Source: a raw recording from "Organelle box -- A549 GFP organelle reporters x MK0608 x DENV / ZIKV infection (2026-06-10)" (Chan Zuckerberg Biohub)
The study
Live A549 human lung adenocarcinoma cells carry one GFP organelle marker and one mCherry virus reporter. Wells are uninfected or infected with the virus matching the reporter, with the replication inhibitor MK-0608 or its DMSO vehicle.

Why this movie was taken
It is one of 16 fields listed for Zika virus plus DMSO (well C4). Fields of uninfected wells and of MK-0608 wells, with the same marker, allow comparison. Top left: GFP-SEC61B (endoplasmic reticulum, ER), maximum projection that may not span the whole cell depth. Top right: label-free phase, one plane. Bottom left: mCherry pAL17, a ZIKV translocation sensor; from general knowledge, not the record, such sensors are anchored in the ER and are built to move into the nucleus if the viral protease cuts them. Bottom right: merge, GFP green, mCherry magenta. Spinning-disk confocal, 0.352 µm per pixel. Four frames, at 0, 6, 12 and 18 h after the first; filming began a few hours after virus was added, dose not given. Cells can move, divide or detach unseen between frames. Fluorescence is shown at gamma 0.7 with fixed contrast; bright parts can saturate. Bleaching, drift and focus are uncorrected. Fields of one well may overlap and are not independent replicates.

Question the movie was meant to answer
Do ER marker distribution, sensor location and cell shape change over 18 h in Zika-infected, vehicle-treated cells, and if so, when and in which cells?

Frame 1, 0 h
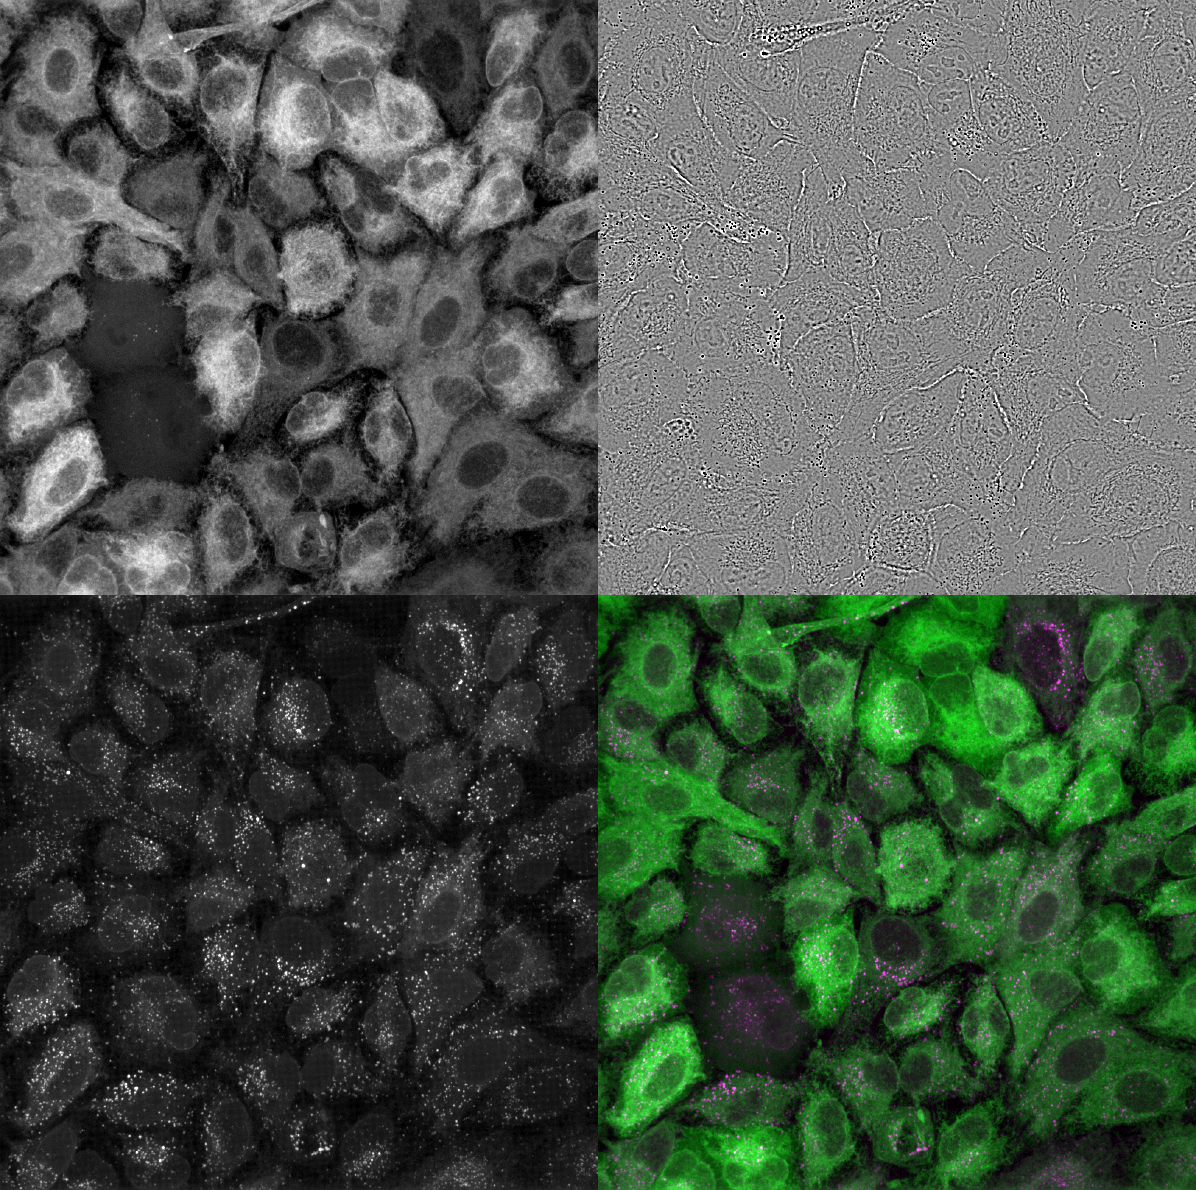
These A549 cells form a nearly confluent epithelial sheet, and the system on trial is their ER. SEC61B belongs to the translocon, the channel through which new proteins enter the ER, so the GFP marker traces a membrane continuous with the nuclear envelope. Zika makes its polyprotein on this membrane and, as known from other work, folds it into replication compartments, often gathering ER beside the nucleus [PMC10754076]. Its protease acts at the ER's cytosolic face, where cutting the sensor should free mCherry to enter the nucleus. DMSO leaves replication uninhibited.

A few hours after virus addition, most cells keep an ordinary ER: it surrounds dark nuclei, outlines many nuclear envelopes and frays into fine tubules at cell margins. Marker level varies widely, and two neighbouring cells almost lack GFP yet carry sensor, so their dimness probably reflects low expression rather than lost ER. The sensor appears mainly as cytoplasmic puncta over a weak diffuse signal that rims some nuclei, as expected for an ER-anchored protein, with no clear nuclear accumulation; the puncta may be mCherry held in lysosomes or aggregates. One rounding cell low in the sheet shows no smooth nuclear outline: its ER surrounds an irregular dark centre, with a few bright GFP patches. It may be entering mitosis or be stressed. Infection cannot yet be assigned to any cell.

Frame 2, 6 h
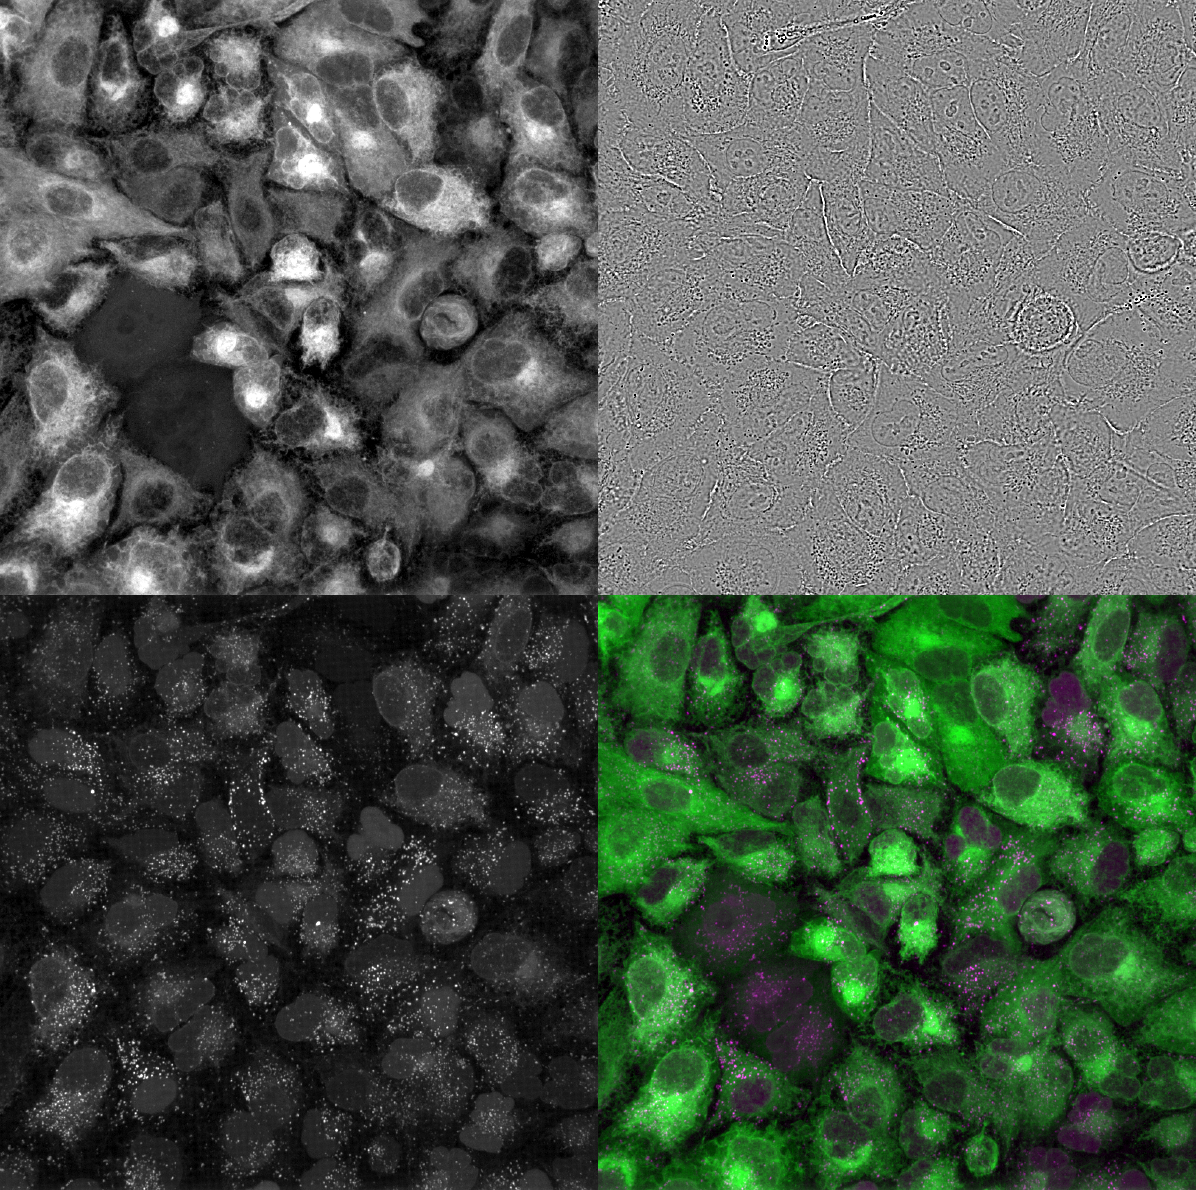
Zika has probably begun producing active protease in some of these cells and is remodelling the ER in more of them. Smooth mCherry now fills a minority of nuclei well above their surroundings, about threefold in the clearest, as expected if the protease frees the sensor from the ER; in most others the rise is slight or absent. Division could admit some mCherry, but is unlikely to explain scattered, interphase-looking nuclei. Puncta persist in the cytoplasm, so they probably represent a separate pool.

Over the same interval, SEC61B has gathered into dense masses beside many nuclei, some of which look indented on that side and a few already lobed, while fine tubules remain at cell edges. This fits ER folding into replication compartments, though cell thickening could add to the brightness. The response is uneven: some spread cells keep an even ER, and sensor entry and clustering do not match in every cell. Part of the mismatch is reporter level, since one cell near the top has a dense ER mass but almost no sensor to cut. Their order is hidden within the interval.

The GFP-poor cells stay dim, supporting low expression. Three nuclei now lie in that patch; two face each other across a narrow gap where one irregular nucleus was outlined at 0 h, so one of these cells has probably divided. A newly rounded cell with a dark central band in its ER may also be dividing rather than dying.

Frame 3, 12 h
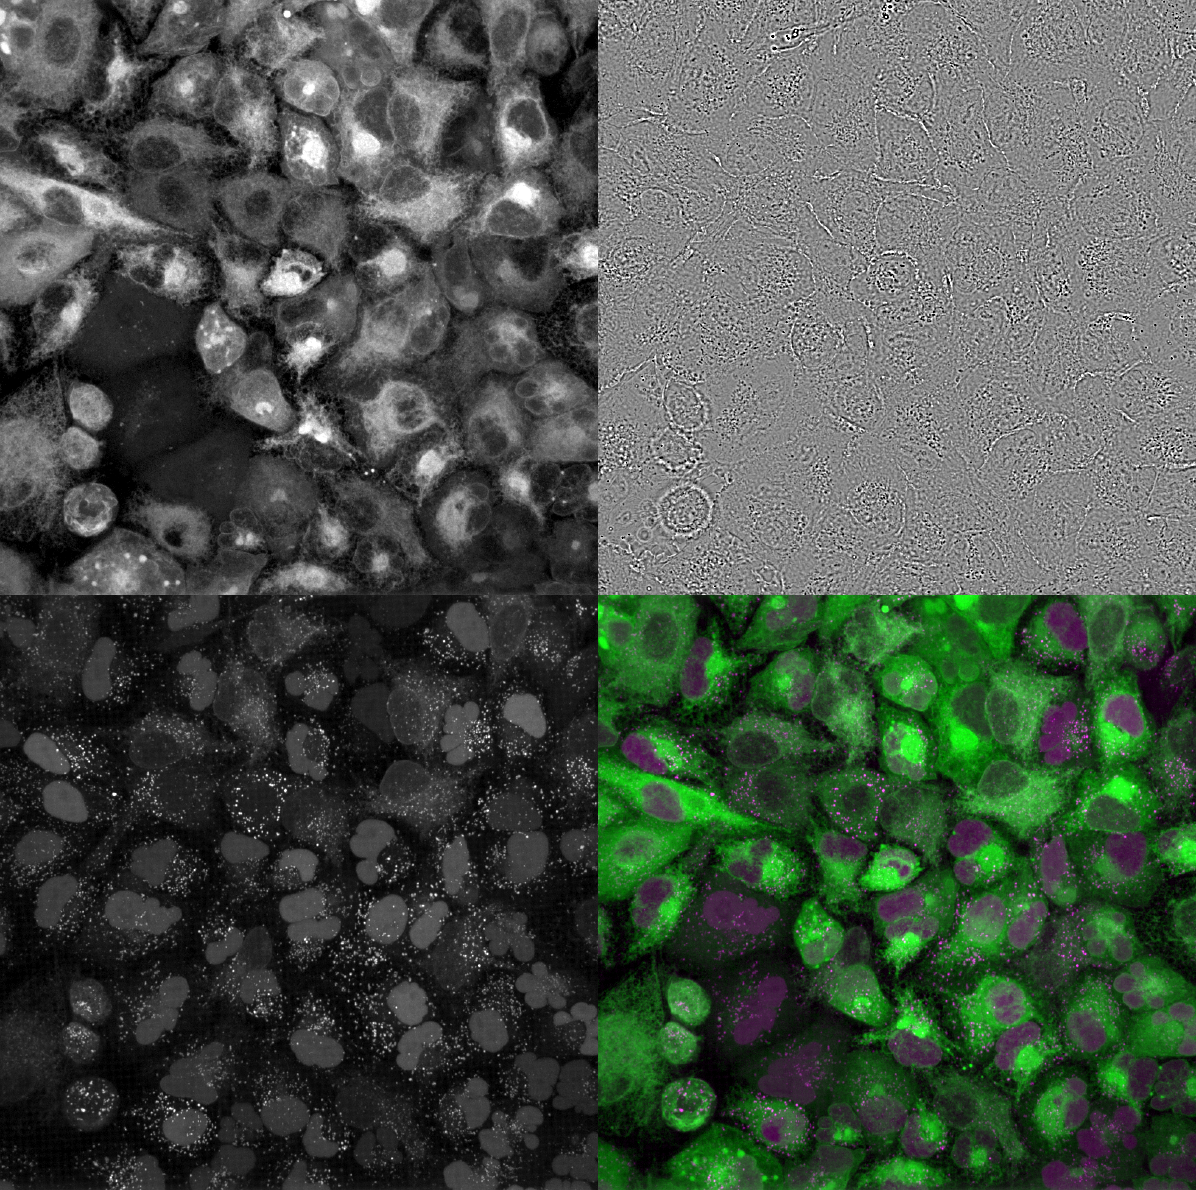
The sensor response has strengthened and spread, probably because Zika protease keeps cutting it while newly made mCherry is imported. More nuclei now stand out well above their cytoplasm, including those of the GFP-poor cells, so nuclear entry does not require high SEC61B expression. A few cells still hold diffuse sensor around darker nuclei, suggesting later or absent infection.

SEC61B has condensed further into compact masses beside or between nuclear lobes, while tubules persist at many margins. This fits continued ER folding around replication sites. mCherry fills many of the rounded lobes, identifying them as nuclear rather than vacuoles; ER crowding or faulty division could shape them. Some cells instead contain several discrete SEC61B patches, perhaps an earlier state, since in other Zika-infected cells scattered ER clusters grow, merge and converge beside the nucleus [PMC10754076].

Two small, round neighbours may be new daughters, and a nearby rounded cell with a dark centre may be in mitosis; its diffuse sensor spreads through the whole cell, as expected once the nuclear envelope opens. Most cells remain spread, so widespread death is not evident.

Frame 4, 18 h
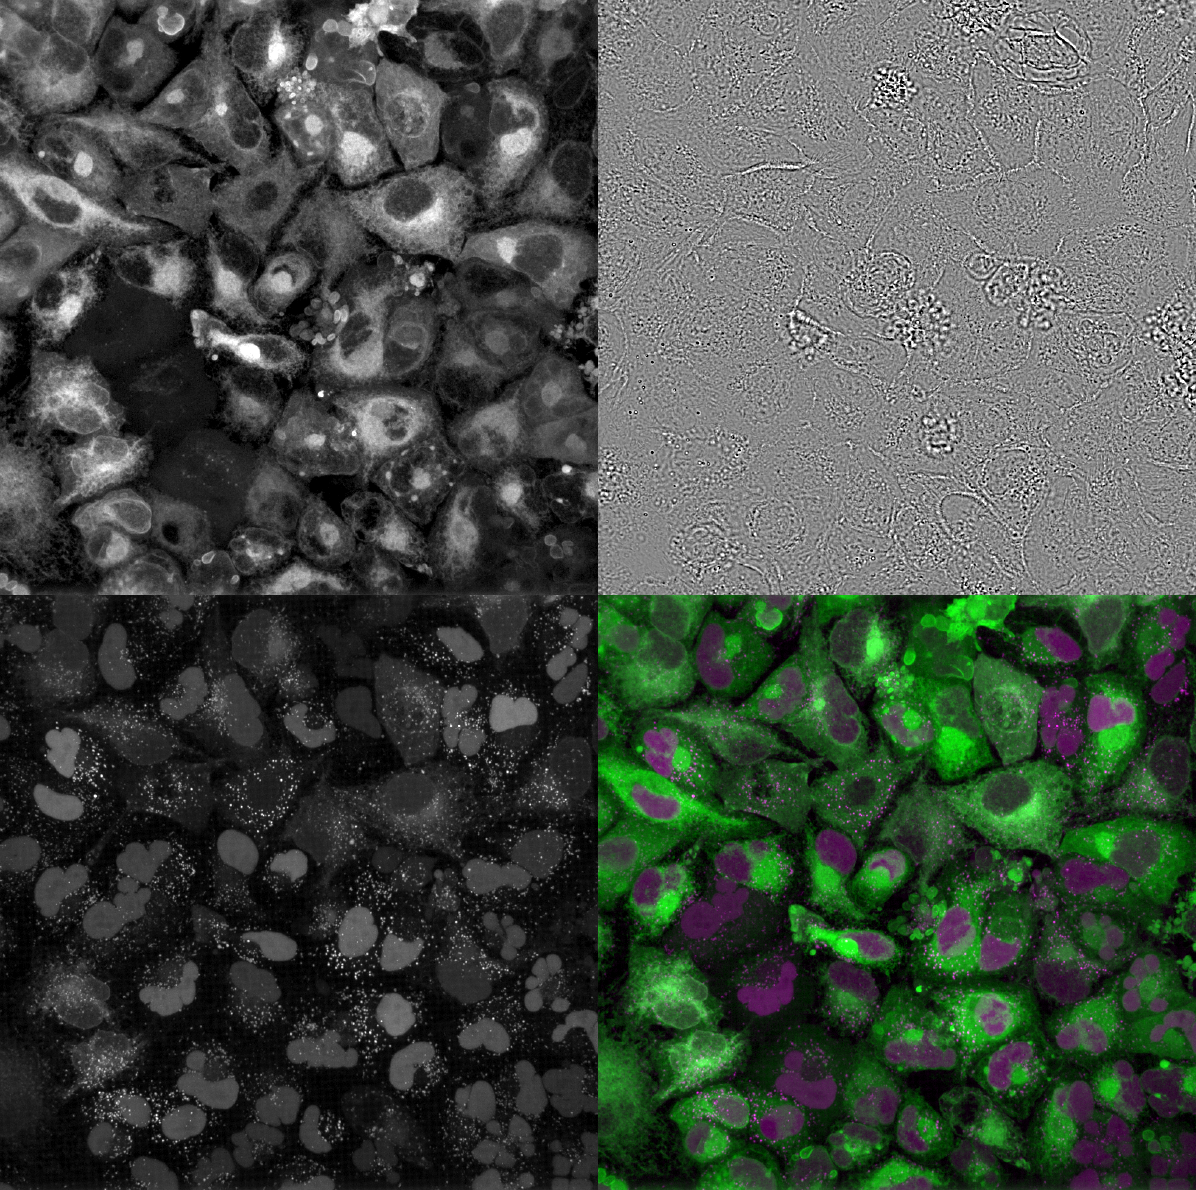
Some cells have now passed from ER remodelling to breakdown: clusters of blebs, absent at 12 h, appear in phase at several sites, some carrying SEC61B-bright vesicles. This looks like apoptotic-type fragmentation, probably a late cost of infection, though handling or light damage could contribute. One cluster lies about where a cell with nuclear sensor and an ER mass stood at 12 h, but the gap hides whether it is that cell. Most of the sheet survives.

In many survivors the SEC61B mass is now a compact body set against a kidney-shaped or lobed nucleus filled with mCherry, as if crowded ER were pressing into it; in another human line, Zika gathers most ER into one such compartment and makes the nucleus concave beside it [PMC8699624]. Nuclei of the GFP-poor cells have also become more lobed, so high marker expression is not required. In one of them a faint ER patch sits in the nuclear notch.

Several cells still keep dark nuclei, and one broad cell does so despite ER gathered beside its nucleus, so ER clustering alone does not identify cut sensor. The two small, round cells have spread and rebuilt a reticular ER with mostly cytoplasmic sensor, which supports their being daughters. Two uninfected DMSO fields at this time lack sensor-filled nuclei, compact ER bodies and bleb clusters, which favours Zika as the cause.

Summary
Zika makes and processes its polyprotein on the ER, so the SEC61B marker can report remodelling of that membrane while the sensor reports protease activity. At 0 h most A549 cells had an ordinary ER around dark nuclei, with sensor in cytoplasmic puncta and a weak diffuse pool. By 6 h a minority of nuclei held mCherry well above their surroundings, SEC61B had gathered into dense masses beside many nuclei, and a few nuclei were already lobed. By 12 h nuclear sensor was stronger and more widespread, the ER masses were more compact, and many nuclei were lobed. By 18 h many surviving cells had a compact ER body against a kidney-shaped or lobed, mCherry-filled nucleus, while blebbed clusters showed that some cells were breaking down. Fine ER tubules persisted at many margins, and some cells kept dark nuclei and a spread ER. Typical SEC61B signal across the field fell by about a third over 18 h but rose in uninfected fields, so bleaching alone is an unlikely reason. Protease release of mCherry and ER folding around replication sites probably explain these changes, but neither was observed directly.

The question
All three features change, so the movie answers the descriptive question clearly for many cells, but only partly as to timing and cell identity. Comparing 0 with 6 h shows strong ER clustering, the first nuclear sensor and the first lobed nuclei; 12 h shows all three strengthening; 18 h adds blebbing. Several cells respond little or not at all. Six-hour gaps hide which change comes first, cells are hard to follow between frames, and no independent stain marks infected cells. The movie alone cannot show that Zika is the cause, but comparison supports it. In two uninfected DMSO fields the sensor stays out of nuclei and compact ER bodies do not form through 18 h, while a second infected field of this well repeats the sequence. In two infected MK-0608 fields, nuclear sensor and ER clusters are weaker and appear mainly at 12 to 18 h, so the drug seems to delay or reduce the response rather than abolish it. Each condition here is one well, so agreement across wells is still needed.

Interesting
First, nuclei become lobed, from 6 h in a few cells and most clearly at 12 and 18 h, even in GFP-poor cells. ER crowding, a weakened lamina or faulty division could cause this. Other work saw nuclei made concave beside the Zika ER compartment [PMC8699624], which favours crowding, but some uninfected cells also have lobed nuclei. I am confident of the shape change and unsure of the cause. Lamin and DNA imaging every few minutes, with and without MK-0608, could separate these.

Second, several spread cells near one another in the upper part of the field keep dark nuclei through 18 h. They carry visible sensor, so they could have escaped infection, be protected by interferon, or cut the sensor poorly. Nearby, a different kind of cell has an ER mass but almost no sensor, so a dim nucleus there does not mean no infection. I am fairly sure of the pattern but not that the grouping is more than chance. Staining for viral RNA, NS3 and an interferon-induced protein would test this.

Third, two probable daughters, round at 12 h, have mostly cytoplasmic sensor and a reticular ER at 18 h. If they did divide, mitosis alone need not leave lasting nuclear mCherry. By contrast, two adjacent cells with nuclear sensor lie at 18 h where a mitotic-looking cell stood at 12 h, so daughters may differ by infection. Confidence is moderate; frequent imaging of divisions in uninfected sensor cells would check it.

